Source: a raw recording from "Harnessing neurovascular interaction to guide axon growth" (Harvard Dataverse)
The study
The authors grow microvessels from human brain endothelial cells (hCMEC/D3, unlabelled) and GFP-labelled human brain vascular pericytes in a collagen/hyaluronan hydrogel inside a microfluidic device, and study vessel alignment, barrier function and interaction with axons. No neurons or axons are described in this assay.

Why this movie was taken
It is one of many recordings of a barrier assay, in which 4-kDa FITC-dextran is perfused through the gel, outside the vessels, with or without thrombin, while several stage positions are imaged. This file is read as static culture (grown without flow), with no thrombin named; day 5 according to the paper. Pump rate and perfusion onset are unrecorded. Cells and dye are inferred from the paper. Grey is 488 nm fluorescence: GFP (bright cells) and dextran (diffuse) share one channel; dye-excluding cells or lumens look dark. Single confocal plane, 59 frames, 61.1 s apart, 0 to 59.1 min from frame 1; 0.82 µm/pixel (field about 630 µm wide). Smoothed and downsized, fixed contrast, gamma 0.7; not registered, so gel or focus drift can move cells or take them out of plane. A field need not contain a lumen, and fields from one device may overlap.

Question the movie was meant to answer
How does dextran fluorescence inside any microvessel lumen compare over time with that in the surrounding gel?

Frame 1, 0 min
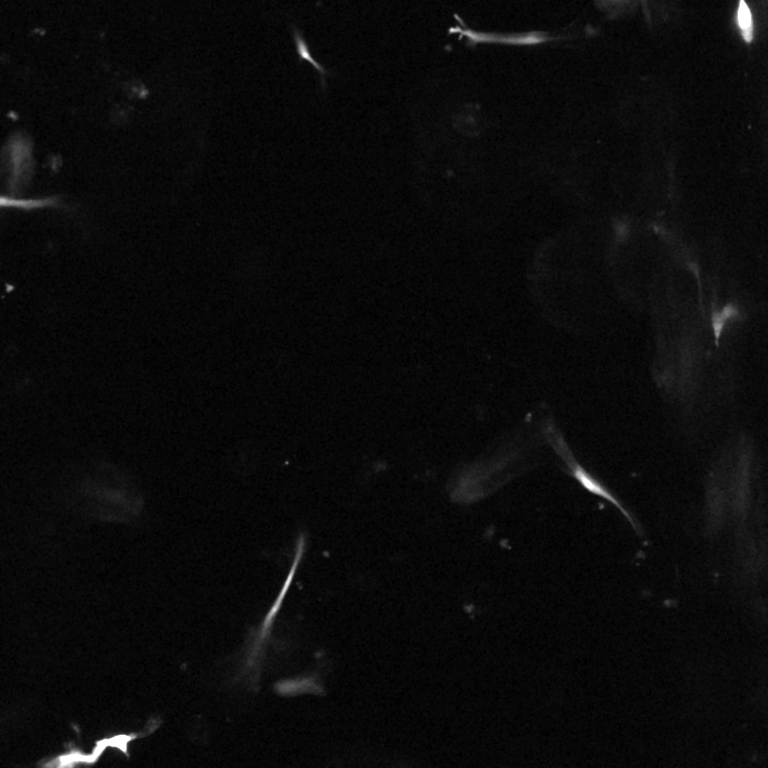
This is a model of the brain microvascular wall, in which hCMEC/D3 endothelial cells can assemble into tubes within a collagen/hyaluronan gel while pericytes settle along them or spread through the matrix. In brain capillaries, tight junctions between endothelial cells restrict passage between cells, and pericytes help maintain that barrier. Here the test runs from outside inward: 4-kDa dextran, small enough to move readily through a hydrated gel, should fill the matrix, and any sealed lumen should stay darker until tracer crosses its wall. These vessels were grown without flow, so they lacked the shear that often strengthens endothelial junctions in other systems.

At this moment the gel holds little or no detectable dextran: the matrix is almost black, and nearly all the signal is probably pericyte GFP. The pericytes are elongated, some over 100 µm long, with tapering processes and, in one, a branched tip, as expected of cells gripping a fibrous matrix. Hazy bodies are probably pericytes above or below the plane; small puncta may be cell fragments. The endothelium is unlabelled, so without tracer around it no lumen can be identified. Faint curved outlines beside the pericytes on one side could mark a vessel wall or just out-of-focus cells.

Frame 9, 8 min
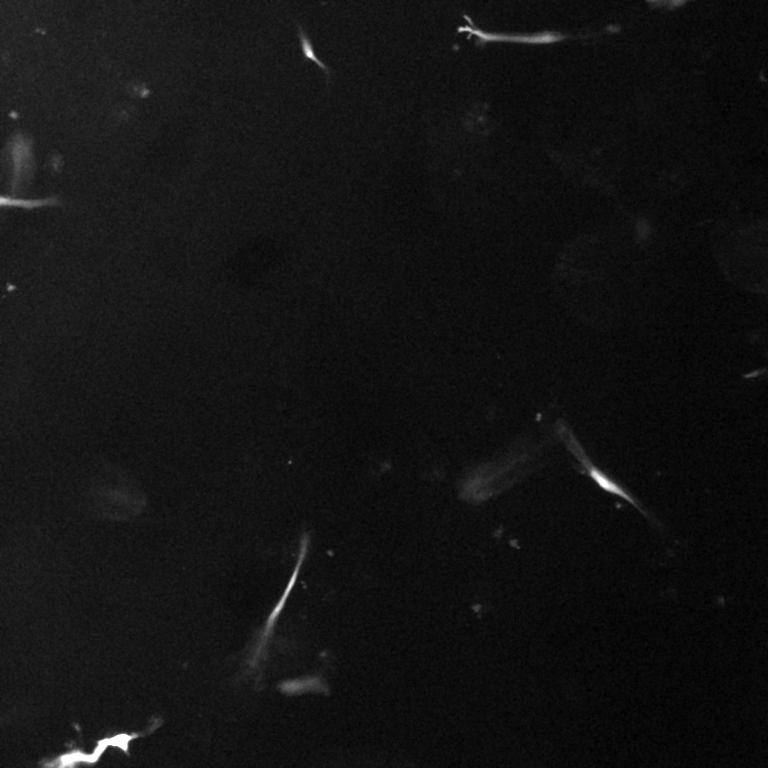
Dextran has begun to reach this part of the gel. The matrix brightens from about 3–4 min, most strongly on one side and especially toward its upper part, and grades to near-black on the opposite side. The tracer is therefore probably entering from the brighter side, carried by diffusion, flow through the matrix or both. Within the brighter gel a soft-edged darker patch, tens of micrometres across, is just emerging. It could be a lumen still excluding tracer or unlabelled cells, but contrast is too low to judge a barrier.

Before this, mostly in the first minute and peaking near 3 min, the gel itself deformed. Cells shifted away from the tracer side, by about 6 µm near it, 18 µm for the far-side pericyte and nearly 50 µm close to the far edge. By 8 min they had all moved back by about 5–7 µm, leaving those on the tracer side almost where they began and those on the far side still displaced. The shared return could be gel relaxation or movement of the device. The graded part persists as a stretch of about 3% across most of the field, with little change in cell shape, so it is matrix strain, perhaps from pressure or swelling as perfusion began, rather than migration. Pericytes at the far edge left the field or plane, but two faint rounded outlines remain, carried along with the gel, and could be thin or out-of-focus cells.

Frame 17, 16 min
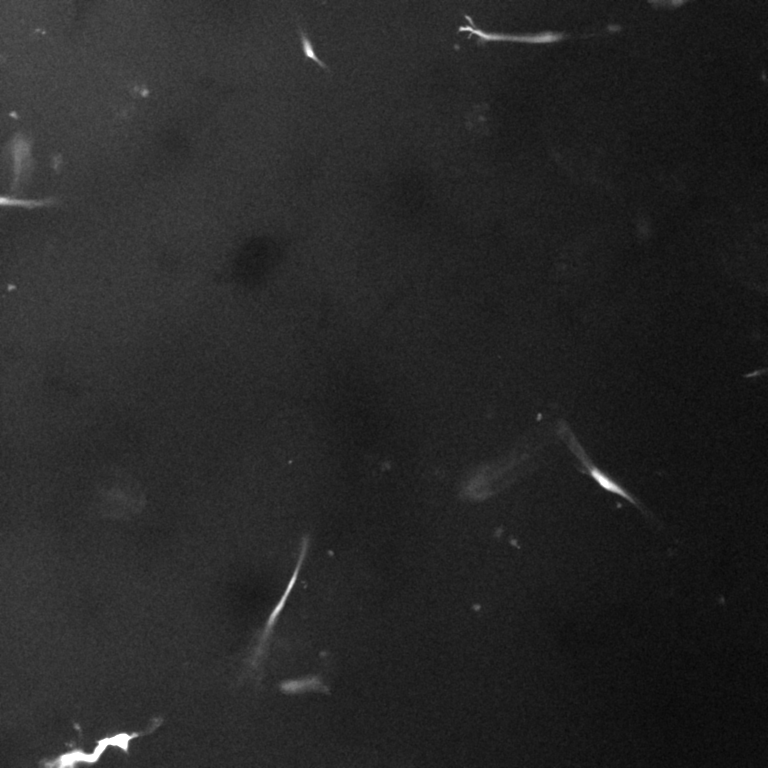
Dextran is still loading the matrix, and the tracer front has now crossed the field: the gel brightens steadily in every frame, and even the far side has lifted slightly from black while staying dimmest. Free diffusion would carry a 4-kDa dextran a few hundred micrometres in 8 min, so diffusion alone could explain this pace, though slow flow through the gel is not excluded.

As tracer surrounds them, structures that take up less of it stand out. The patch noted at 8 min is now a clear dark body about 40 µm across, and fainter ones have appeared, including one beside the long lower pericyte. Each could be a lumen sealed by endothelium or a cluster of unlabelled cells. None shows a tube or distinct wall, and their soft edges suggest they lie partly out of plane. Their growing contrast mostly reflects the brightening gel, so it does not yet measure a barrier.

The pericytes hold position and shape, so the early gel stretch has stopped.

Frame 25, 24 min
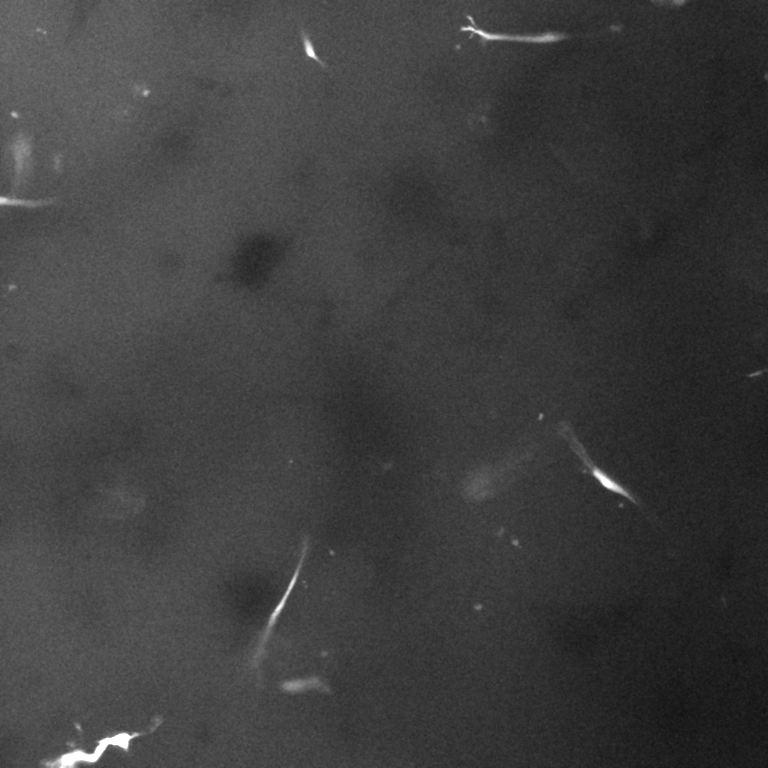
Dextran keeps loading the matrix without a plateau. The gel brightens steadily and the far side is now clearly above black, but it still lags, so the tissue is not yet at equilibrium and the tracer source is probably still feeding it from the same side.

The rising tracer outlines more excluding structures. The 40-µm body is sharper and slightly lobed, the one beside the long lower pericyte is more distinct, and new patches appear even on the dim side. Most are compact or irregular and none shows a walled tube, so unlabelled endothelial clusters remain as plausible as short lumen sections. The main body's interior has also brightened somewhat, but less than the gel. That could be tracer entry or out-of-focus light from dextran above and below, so it does not show a leak.

The pericytes essentially hold their position and shape. Fainter GFP bodies and tips are fading, probably because the gel now approaches their brightness, though slight focus drift could contribute.

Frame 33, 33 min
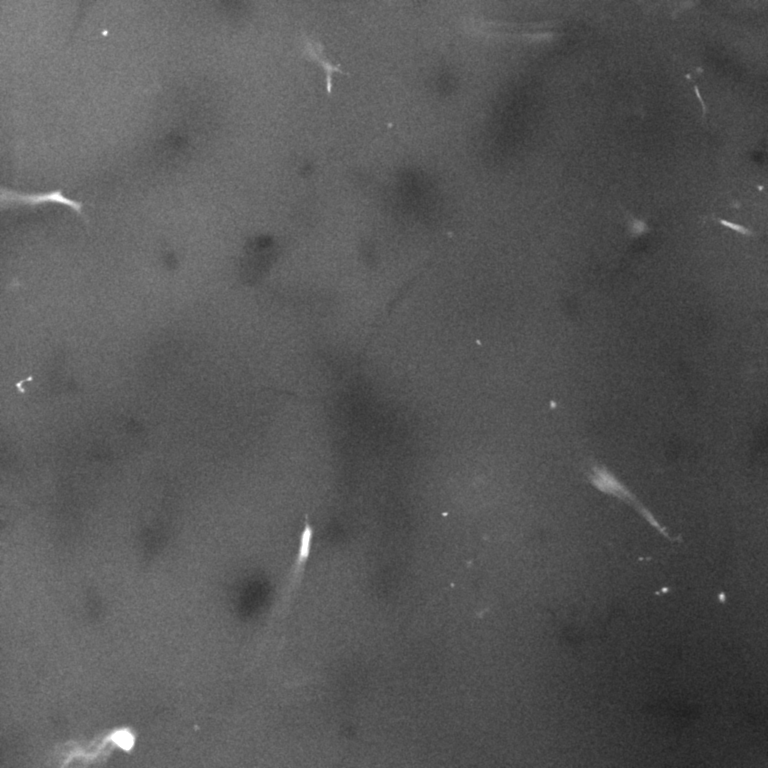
The imaged plane jumped to a different depth in the gel between about 26.5 and 27.5 min, so most cell changes here are a new optical section, not behaviour. All over the field at once, some pericytes blur or vanish while others appear, and those present in both planes expose different parts: the long lower pericyte now shows a bright, blunt, probably soma-containing end and a blurred process. These pericytes therefore run obliquely through the matrix. Another field recorded in this static series also changes focus at about this time, which points to the stage or device rather than the cells. After 28 min the pericytes hold still to within about a micrometre, though focus settles a little further.

Dextran keeps loading, since the gel still brightens within the new plane and the far side still lags.

The 40-µm body is now greyer and patchy with a small dark core, probably because this plane grazes its edge, so this is not evidence of tracer entry. The body beside the lower pericyte is sharper and stays at about half the gel's brightness through 33 min, showing continued exclusion. Faint thin processes leave its rim, which suits a cell or compact cluster better than a tube in cross-section. A broad, elongated shadow at the centre could be a vessel out of plane or a cell cluster; no walled lumen is resolved. Lumen-to-gel comparisons should restart at 28 min.

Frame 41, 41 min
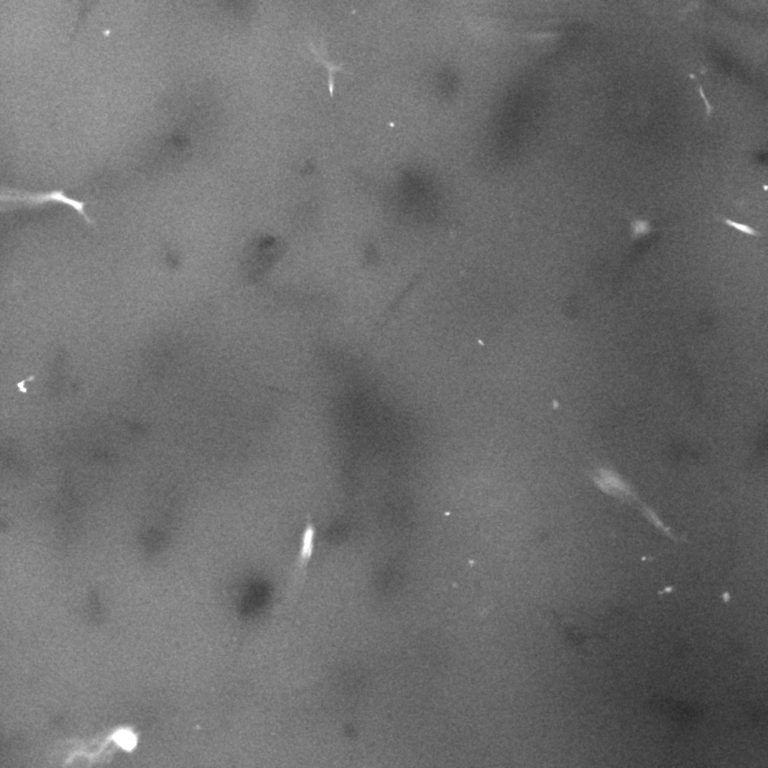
Dextran is still loading the matrix nearly 40 minutes after it arrived, and as fast as at any time so far: gel fluorescence rises by almost 40% through the interval. The far side still lags, so the gel around the cells has not reached a steady concentration.

The brighter matrix reveals more of the unlabelled cells, probably endothelium. On the dim side, an irregular body with thin dark extensions looks more like a spreading cell or small sprout than a tube. Nearby, a small angular pericyte lies against a dark elongated body, which could be pericyte–endothelial contact or mere overlap. The elongated shadow near the upper edge seems to continue into a curved band, making it a reasonable vessel candidate, but no wall is resolved. The body beside the lower pericyte brightens in step with the gel, holding at about half its level. A lumen filling through a leak should instead gain on the gel, so out-of-plane dextran explains this brightening more simply than entry.

The pericytes keep their form. Cells and puncta on both sides shift the same way by only about 2–4 µm, with no measurable stretch between them, suggesting movement of the whole gel or stage rather than migration. One pericyte's tip sharpens while another's process fades, consistent with slow focus drift, which still limits lumen-to-gel comparison.

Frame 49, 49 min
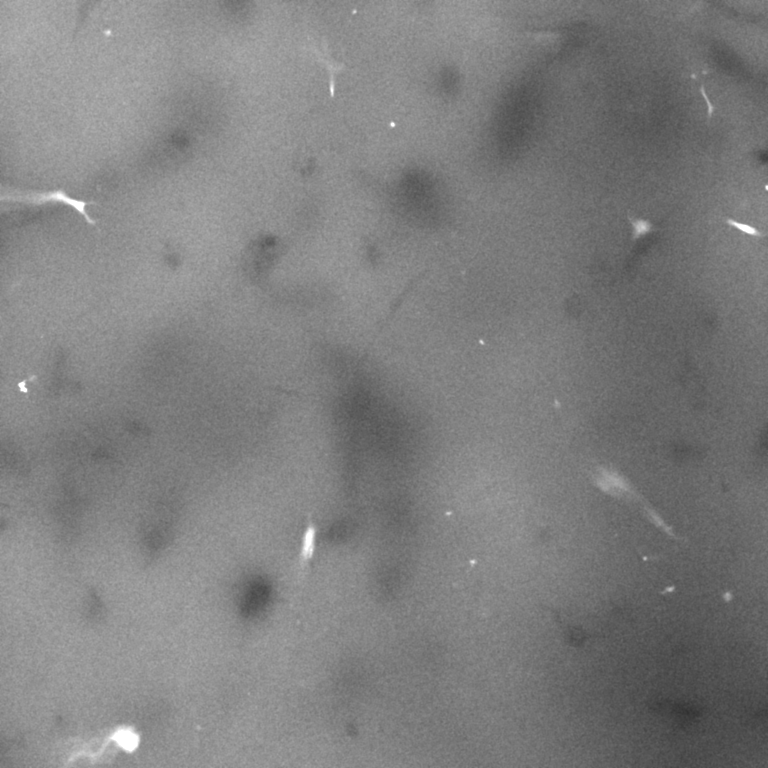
Dextran is still accumulating in the matrix at nearly the same pace, adding about a quarter to the gel's brightness in this interval. The far side, especially its lower part, remains dimmest but is catching up, as its brightness relative to the tracer side rises. The dim side is therefore at least partly tracer arriving late, and the gel is still not at equilibrium.

The body beside the lower pericyte stays at about half the gel's brightness, and the central and upper shadows at about two-thirds, without gaining on the gel. Exclusion therefore lasts at least 20 min in this plane, but tracer-impermeable cell bodies would do the same, so it does not establish a sealed lumen. The upper shadow and its curved continuation are clearer, yet still show no wall.

On the dim side, the small angular pericyte keeps its short processes and stays against the dark elongated body, so the contact or overlap is stable. The irregular body below also keeps its thin extensions in the same places, so a spreading cell or small sprout remains plausible, with no visible growth. Slow focus drift probably explains the fading of other processes. Cells and puncta across the field shift together by only about 1 µm, again without evident migration.

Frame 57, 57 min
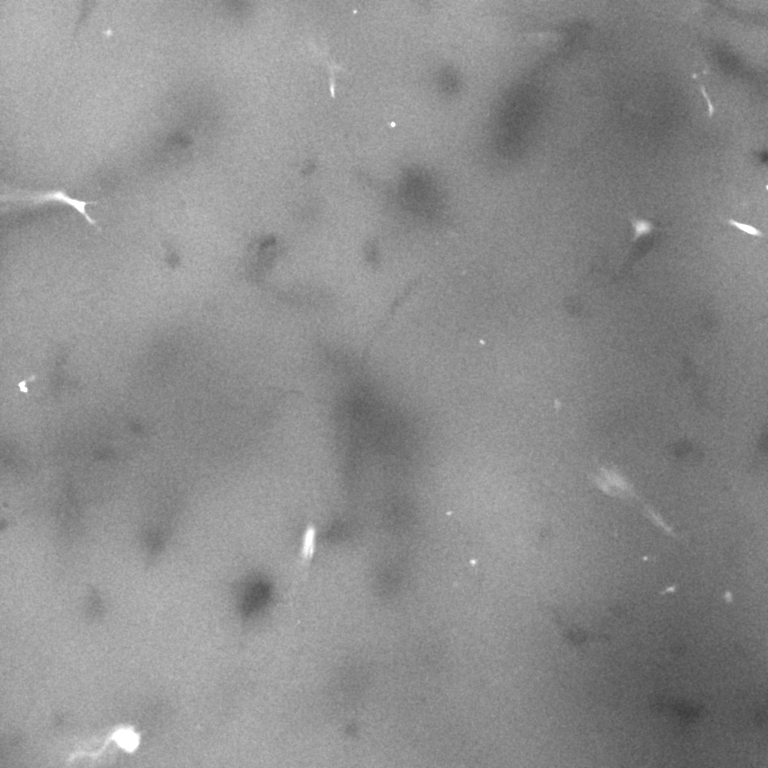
Dextran is still accumulating in the matrix only slightly more slowly than before: the gel brightens by about another sixth while its lower far side remains darkest but continues to catch up. Nearly an hour after recording began, the tissue is still short of equilibrium and shows no plateau.

The body beside the lower pericyte and the central and upper shadows keep their shape and stay at nearly constant fractions of the gel's brightness, about a half and two-thirds. Exclusion in this plane has now lasted about 29 min, but without a resolved wall it could still come from lumens or intact, tracer-impermeable cell bodies. The former 40-µm body alone has crept closer to the gel, from about 0.75 of its brightness at 33 min to 0.80 now. That could be slow tracer entry, but focus drifting off the body would look the same. This field therefore gives no secure lumen-to-gel comparison.

The irregular dim-side body still carries its thin dark extensions, neither growing nor retracting visibly, so a resting, spread cell is at least as likely as a sprout. The tapered dark body still lies against the angular pericyte, consistent with stable contact or overlap. Pericytes neither migrate nor visibly retract.

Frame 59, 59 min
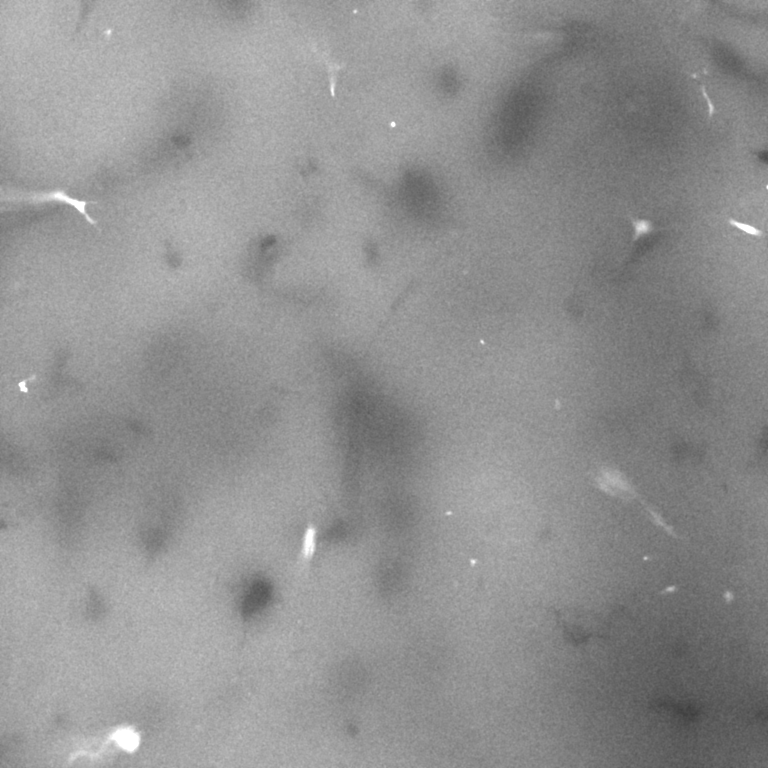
Dextran is still loading the matrix when the recording ends. Even in these last two minutes the gel brightens by about 4%, at the same rate as during the preceding minutes and on both sides of the field, so it has reached no plateau. The lower far side is still darkest, at a little over half the brightness of the tracer side, compared with about a third just after the plane changed. A fixed difference in illumination would not shrink in this way, so much of the dimness is late-arriving tracer, although uneven light or out-of-plane cells may account for the rest.

The body beside the lower pericyte and the central and upper shadows remain darker than the gel, about 31 min after the plane changed, and still at the same fractions of it. Something there excludes a 4-kDa tracer, but it could be cell bodies as easily as sealed lumens: in another static-culture field, a slender spindle-shaped cell also stays at a nearly steady fraction of its gel. The pericytes, the thin dark processes and the body against the angular pericyte hold position and shape.

The field shows dextran filling the matrix around excluding structures and no abrupt filling, but it cannot show how tight these static-cultured vessels are.

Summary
In this brain-microvessel model, unlabelled endothelial cells can form tubes in a collagen/hyaluronan gel and GFP-labelled pericytes spread through the matrix. Dextran perfused outside should fill the gel, while a sealed lumen stays dark until tracer crosses the endothelium. At 0 min the gel was nearly dark and only pericytes showed. It stretched by about 3% during the first 3 min, carrying cells from about 6 µm near the tracer side to nearly 50 µm close to the far edge; by 8 min the whole field had moved back a few micrometres, but the stretch remained. Tracer arrived from about 3–4 min, brightest on one side, and had spread across the field by 16 min, a pace that diffusion alone could explain. As the matrix filled, tracer-poor bodies emerged, some probably endothelial cells or clusters. The imaged plane jumped to another depth at about 27 min, so earlier and later cell profiles cannot be compared directly. Loading was fastest around 33–41 min and slowed only slightly afterwards, with the gel still brightening at about 2% per minute when the recording ended. Several bodies stayed darker than the gel to 59 min. Apart from the early stretch and small shared shifts, pericytes neither migrated nor visibly retracted.

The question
The movie answers this only partly. It clearly shows the gel side: near-black at 0 min, loading by 8–16 min, much brighter by 33 min and roughly doubling again by 59 min, without a plateau. The lumen side is missing, because no walled lumen is resolved. In the later plane, the body beside the lower pericyte stays at about half the gel's brightness from 28 to 59 min, and the central and upper shadows at about two-thirds (compare 33, 49 and 59 min). Their own brightness more than doubles, but only in step with the gel. That fits out-of-plane dextran better than progressive filling, which should raise the ratio. Intact cell bodies would behave the same way, and the lower body's thin processes suggest it is one or a small cluster. The former 40-µm body rises from about 0.75 to 0.80 of the gel between 33 and 59 min, which could be tracer entry or focus drift. Barrier tightness therefore cannot be judged, and with no thrombin comparison here, neither can its effect.

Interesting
1. The gel stretched unevenly at the start, before tracer was visible, moving cells on the far side most, and the stretch lasted at least to 26 min. Another static field showed only a small shared shift at this time, so the stretch was not general. Perfusion may load cells mechanically as well as deliver dye. I am confident of the displacement, less so of its cause. Tracking embedded beads while recording pressure, with and without flow, would test it.

2. Many pericytes lie in the matrix without a visible vessel, and some run obliquely through it; one angular pericyte abuts a dark elongated body throughout the later plane (about 29–59 min). Pericyte recruitment may be incomplete in static culture, but a single plane misses contacts above and below. Confidence is low to moderate. Confocal stacks with CD31 and basement-membrane staining, in static and flow cultures, would show the true coverage.

3. An irregular dark body on the far side keeps thin extensions in the same places for half an hour (about 29–59 min), without visible growth. It could be a spread endothelial cell or a small sprout at rest. Confidence is low. Labelled endothelium imaged in stacks over many hours would show whether it extends and opens a lumen.

